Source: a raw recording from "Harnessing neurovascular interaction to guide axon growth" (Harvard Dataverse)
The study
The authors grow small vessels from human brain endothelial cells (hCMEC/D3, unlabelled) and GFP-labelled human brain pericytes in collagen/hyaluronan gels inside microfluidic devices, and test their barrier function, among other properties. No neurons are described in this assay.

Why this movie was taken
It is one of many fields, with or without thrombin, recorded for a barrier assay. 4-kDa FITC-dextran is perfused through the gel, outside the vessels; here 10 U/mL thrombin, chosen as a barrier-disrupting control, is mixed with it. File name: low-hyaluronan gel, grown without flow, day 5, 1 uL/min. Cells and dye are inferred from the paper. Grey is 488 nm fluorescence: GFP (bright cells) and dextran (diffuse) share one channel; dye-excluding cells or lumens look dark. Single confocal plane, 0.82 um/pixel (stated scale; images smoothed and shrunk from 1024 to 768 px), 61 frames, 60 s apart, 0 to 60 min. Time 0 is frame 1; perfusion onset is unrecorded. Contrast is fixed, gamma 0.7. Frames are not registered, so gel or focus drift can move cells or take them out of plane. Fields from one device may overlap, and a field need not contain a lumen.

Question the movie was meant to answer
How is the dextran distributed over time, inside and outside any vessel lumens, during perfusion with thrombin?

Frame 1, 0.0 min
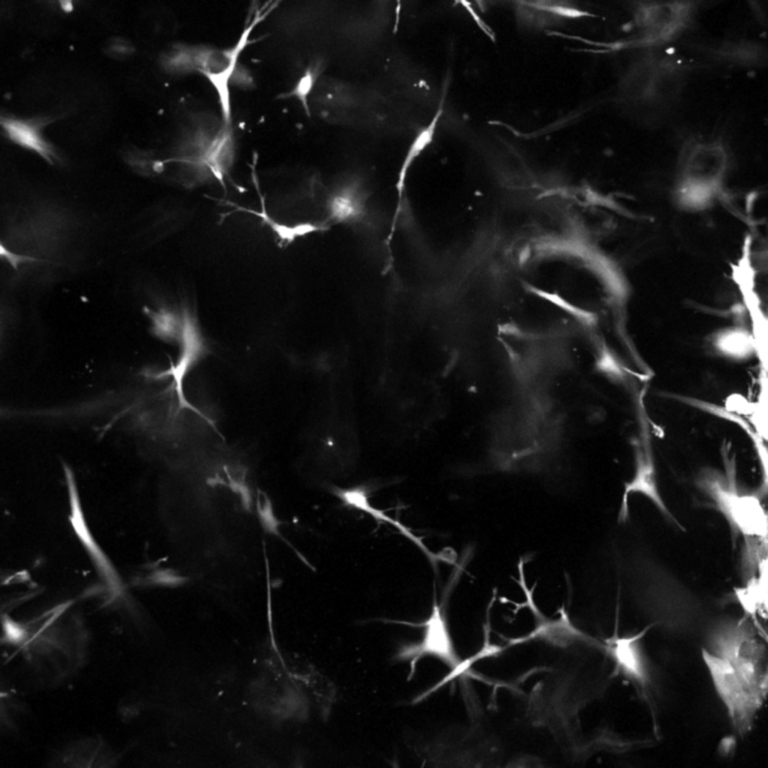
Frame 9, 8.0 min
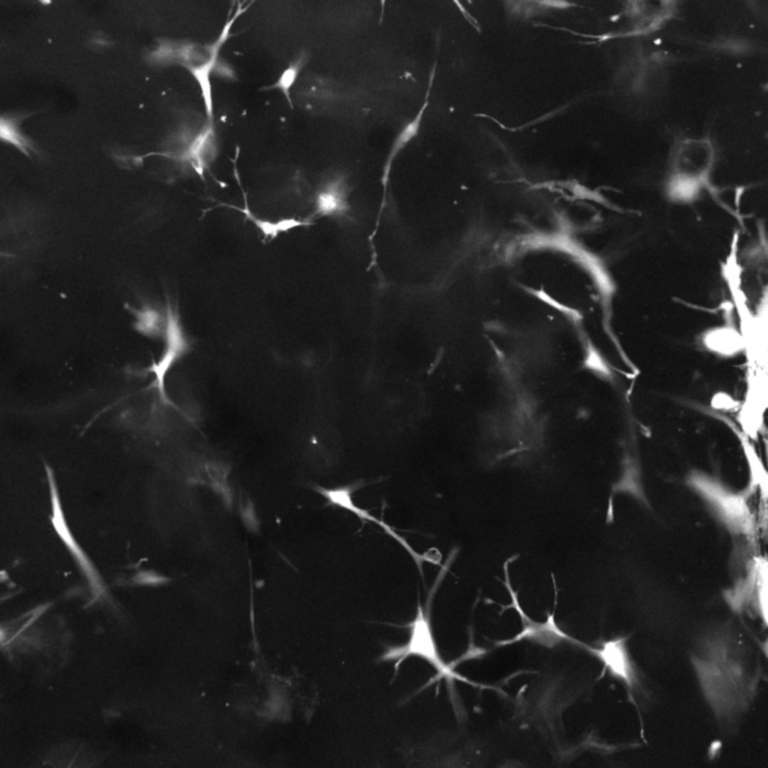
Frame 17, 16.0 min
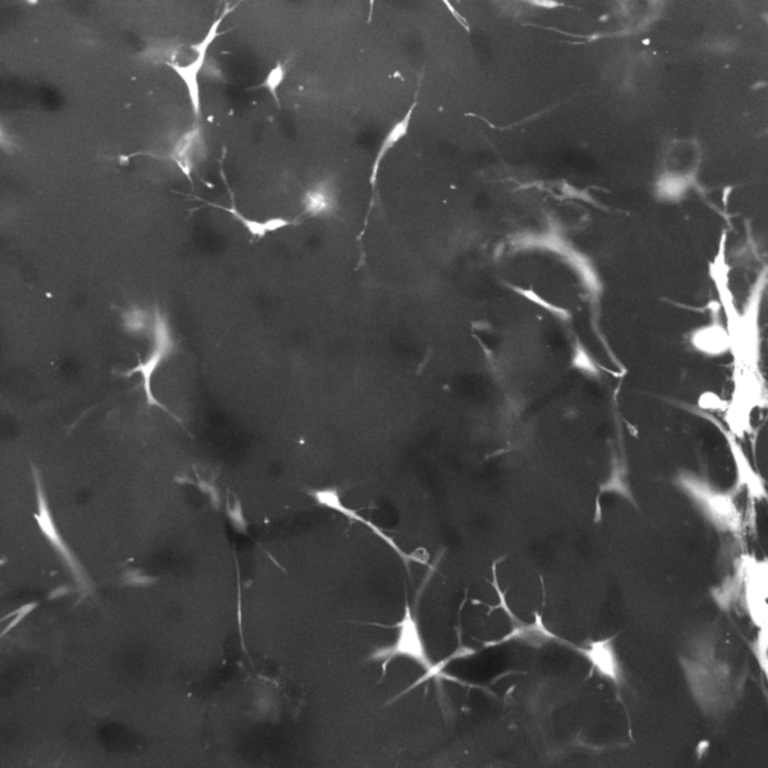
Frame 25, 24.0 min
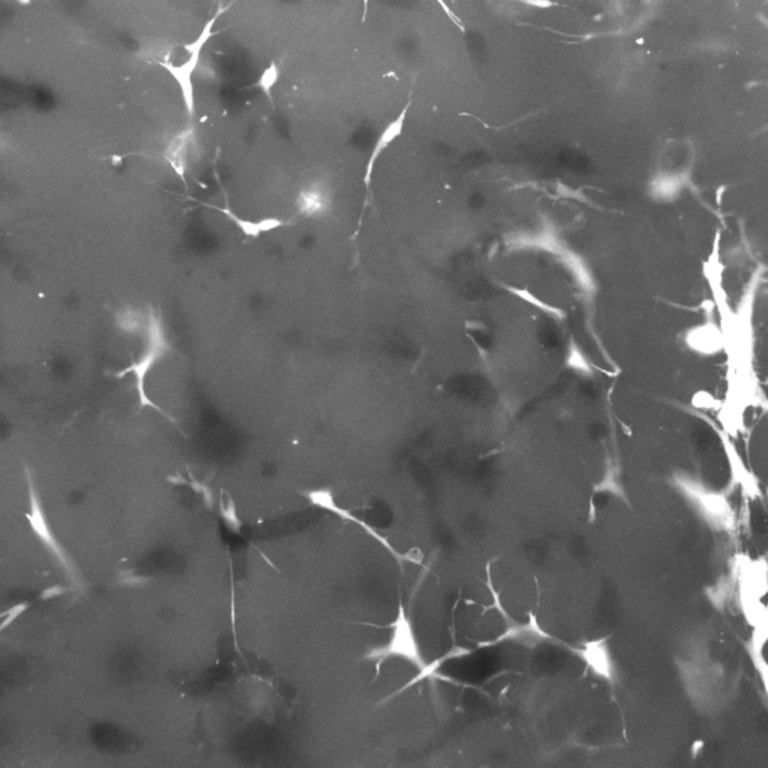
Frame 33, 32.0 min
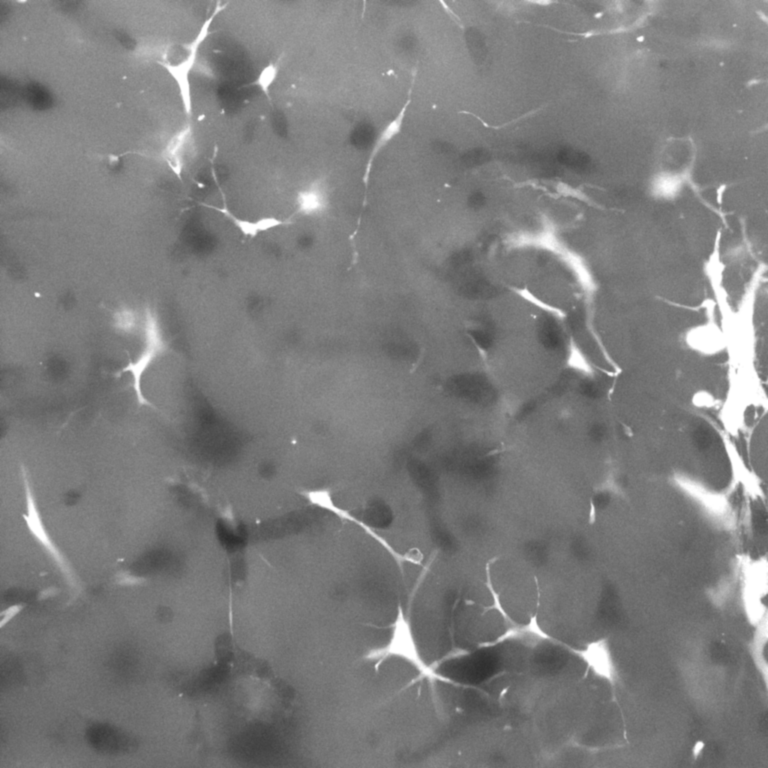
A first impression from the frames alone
A GFP-bright process gives way to a dye-excluding dark strand along nearly the same path. At 0 to about 30 min a thin GFP-positive process curves from the crowd toward the arch group. From about 37 min it has faded, and by 44 to 60 min a dark strand follows almost the same curve. A process with modest GFP that excludes dextran would be bright in dark gel, match the gel at intermediate loading, then look dark. If so, some 'endothelial' dark strands are GFP-dim pericyte processes, and some fading the notes blamed on focus drift is contrast matching. Focus moving to an endothelial strand running beside the process remains possible.

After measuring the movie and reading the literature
Bright cell process replaced by a dark strand
In one place in one gel, a glowing arm of a vessel-support cell was replaced by a dark strand along almost the same line; the glow had already dropped by more than half before dye arrived, so a shifting focal plane explains it better than dye overtaking a steady dim arm, though no depth stack exists to prove it.

What cannot be tested comes first: there is no z-stack and no second colour, so neither the depth nor the cell type of the dark strand is known. This report concerns one process in one movie.

Pericytes carry GFP and the perfused dextran glows in the same channel. A cell that excludes dextran could look bright in dark gel and dark once the gel outshines its GFP. The first reader proposed that one process does this.

The event is real. After registration, a GFP process runs from the crowded cells toward the arch group, and a dark strand later follows nearly the same line, within about 0-4 px. Contrast at x704-716 goes from +81 to -20 against noise of about 1 unit.

A steady process should hold its own intensity. This one lost more than half in the first 8 min, while the adjacent gel was at 10 or less, then partly recovered and faded; single unaveraged frames agree. That meets the first reader's refuting condition. Of 29 GFP objects, 10 fell and 7 rose by more than 30% over the same minutes, and all 10 that fell partly returned, as expected of a moving focal plane and not of bleaching. The inversion also came at gel of about 100 where the process had peaked at 129-155. Defocus alone cannot reverse contrast, so either another dye-excluding object entered the plane or GFP in this process is very uneven. Across four thrombin movies, two overlapping, 36 of 50 vacated patches turned dark although their GFP had exceeded the final gel, so bright-to-dark replacement there does not require contrast matching if GFP is uniform.

Some evidence is weaker. Three GFP-free strands deepened at the same time, but I chose them because they are dark late. An unselected count was mixed: 8 of 21 deepened, 6 became shallower and 7 did not change, and of 22 already dark at 24-32 min only 4 deepened. Structures leaving and entering the plane would do this, but a general deepening is not supported. Close agreement of path and locally of width also favours a single object. Sites vacated by GFP are dark more often than nearby gel in 4 of 4 thrombin movies, one marginally, which fits either pericytes lying on endothelial strands or dark pericyte cytoplasm.

I favour focus or gel drift revealing an apposed strand (about 70%, inferred). Apposition is plausible because brain pericytes recruit to endothelial tubes in collagen (PMC11219904). GFP-poor cytoplasm of the same process remains at about 15%.

No passage found in the source paper discusses this. Nearest is shadow imaging with cells and dye in one colour (PMC10902105). What remains is a caution: in unregistered single planes, a bright-to-dark change should not by itself assign cell type.

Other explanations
A. Contrast matching of one steady GFP-dim process (first reader): about 5%. Its refuting condition, process falling before gel loads, is met. C=f(G-D) should be one falling line against gel D; slopes at x704-716 are -8.8 (0-8 min), +0.29 (8-20), -0.57, -0.40, -0.20. At x=712-718 the process peaked at 129-155, a lower bound on G, yet inverted at gel 99-101; this assumes locally uniform GFP. Not excluded by brightness left of x=706. 
B. Same process, GFP-poor or thinner parts entering the plane as focus moves, so dark pericyte cytoplasm is seen: about 15%. For: path and locally matching width. Against: needs very uneven GFP; in-focus thin processes nearby stay brighter than full gel; darkening is not concentrated where earlier GFP was dim in field07 (0.59 dimmest, 0.73 brightest bin) or field03 (0.50, 0.74), but is flat or mixed in field05 (0.58, 0.59) and weakly reversed in field04 (0.52, 0.44). 
C. Bleaching, retraction or thrombin response: about 4%. D. Optical shadow from an overlying cell: about 4%, untested. E. Misregistration or chance overlap: about 2%.

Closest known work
Nearest: PMC10902105 (passages opened), shadow-imaging review: labelled cells and extracellular dye can share one colour and detector and be separated by intensity because labelled cells are usually much brighter. Same optics; no bright-to-dark process described. PMC8341626 (passages opened): dextran negative contrast makes cells dark, GFP level varies between cells; separate colours for GFP and dye. PMC11219904 (passages opened): GFP human brain pericytes recruit to endothelial tubes in 3D collagen, making apposition plausible; no dextran contrast. PMC6551886 (abstract only). Left as new: only the example of a pericyte process and dark strand swapping in an unregistered single plane, which is a caution rather than a biological result.

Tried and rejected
Overlap of all early GFP with late dark gave no excess over shifted masks in any thrombin movie, partly because much GFP stays bright; restricting to vacated GFP gave an excess, but dark fraction depends on distance from bright cells, so it is suggestive only. General deepening of GFP-free strands was tested and not supported. Profiles at x716-728 are contaminated by a bright neighbour. A base-saturation probe missed the process beyond x=728. Late fits at x656-668 were unstable. Raw-data handling: display gamma was undone and 8-bit clipping affects about 1% of the field, not the path. Averaging, registration and time excerpting do not create the fall (single frames). But each frame is one optical slice, not a projection, so an axial shift alone can create the bright-to-dark swap; smoothing and the unknown slice thickness can merge neighbours.

